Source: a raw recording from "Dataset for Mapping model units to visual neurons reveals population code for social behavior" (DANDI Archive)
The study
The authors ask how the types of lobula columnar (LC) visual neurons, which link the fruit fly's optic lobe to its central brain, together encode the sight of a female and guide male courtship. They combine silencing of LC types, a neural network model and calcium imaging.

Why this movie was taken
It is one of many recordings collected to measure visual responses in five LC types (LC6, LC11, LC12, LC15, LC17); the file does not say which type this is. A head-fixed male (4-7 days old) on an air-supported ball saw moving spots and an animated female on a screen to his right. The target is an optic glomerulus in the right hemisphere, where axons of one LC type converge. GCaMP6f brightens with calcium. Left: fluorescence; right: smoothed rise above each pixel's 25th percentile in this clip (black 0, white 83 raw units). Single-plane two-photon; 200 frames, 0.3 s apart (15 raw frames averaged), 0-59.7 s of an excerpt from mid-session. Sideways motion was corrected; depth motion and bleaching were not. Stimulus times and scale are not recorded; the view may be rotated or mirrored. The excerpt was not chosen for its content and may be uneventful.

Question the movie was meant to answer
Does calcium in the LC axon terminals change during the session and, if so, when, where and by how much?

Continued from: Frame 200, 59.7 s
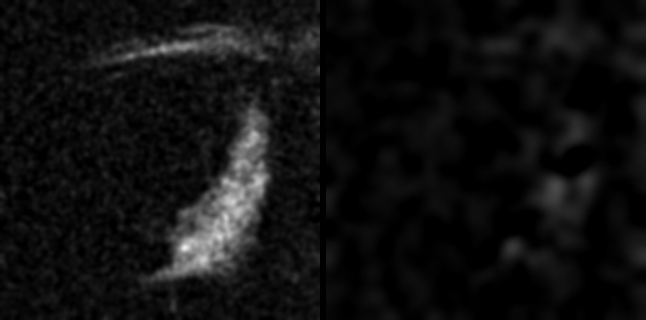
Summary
LC neurons carry visual features from the lobula to an optic glomerulus, where calcium entering their terminals triggers transmitter release onto central-brain neurons. For the first 44 s the terminals stayed near rest. GCaMP6f varied by about 5%, sometimes for 1 to 2 s (7.2 to 8.4, 15.6 to 17.4 and 25.2 to 26.1 s), but often together with the separate strand, so movement could explain much of this. A strong rise then began at about 45 s, filled most of the glomerulus by 45.9 s and peaked near 46.8 s, with a bright streak leading into branch-like structures in the wide part. It was back near rest by 48.3 s. A weaker band peaked near 52.8 s and had gone by 53.7 s. A third rise, in the wide part and middle but hardly in the tapered part, peaked near 58.8 s and had fallen to flicker level by 59.7 s. Many axons probably fired together in the first and third rises, after which pumps and buffers cleared the calcium with a half-time of about 0.3 s. Depth shifts cannot be excluded but are not needed for the main rises and falls. A visual object is the likeliest drive, but this recording does not show one.

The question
The movie answers it partly. Measured against the background, glomerular GCaMP6f rose by at least half at about 45 to 48 s, by about 15% at 52 to 53.5 s and by about a quarter at 58 to 59.5 s. The best evidence is the spread through the neuropil at 45.9 to 46.8 s and 58.5 to 58.8 s, far above the earlier variation. The separate strand rose too, by up to a fifth in the first event, but proportionally much less. Signal was strongest in the wide part and along the concave streak in the first event, and where the middle meets the wide part and along the convex middle in the third, so different axons were probably engaged. The first exceeded 83 raw units over a wide area, hiding its local peaks; the third only just reached that level, and the second about half of it. The background darkened during the first two, so the map understates them. Depth motion leaves amplitudes uncertain, and the cause cannot be assigned without stimulus times.

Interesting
1. Background light fell at 45.0 to 46.8 s, gradually, and at 51.0 to 52.8 s, abruptly, then jumped back as calcium peaked or levelled off; it dipped slightly at 58.5 to 58.8 s. Spells of about the same 2 s length occur in other flies of this dataset, in one case also 6 s apart, and some coincide with rises while others do not. A dark object covering part of the screen, and so reducing stray light, would fit, and the gradual fall resembles an expanding or approaching one. A detector or processing offset is the alternative. Confidence that these mark stimuli is moderate. Test by aligning them with the stimulus log and recording with the screen off.

2. The streak at 46.8 s looks like one axon, or a tight bundle, with strongly loaded branches, and a similar band returned at 52.8 s. A few neurons may dominate a response. The tapered part looked narrow mainly because this core brightened, but a small depth shift could still have helped to expose the fibre. Confidence is low to moderate. Test with volumetric imaging, a calcium-insensitive red marker and sparse labelling.

3. The peaks are about 6 s apart, which matches the onsets of the two dark spells (45.0 and 51.0 s). Repeated stimuli are the likeliest reason; arousal or rhythmic body movement is less likely but possible. Confidence is low to moderate with three events. Test against stimulus, ball-motion and proboscis records over the whole session.

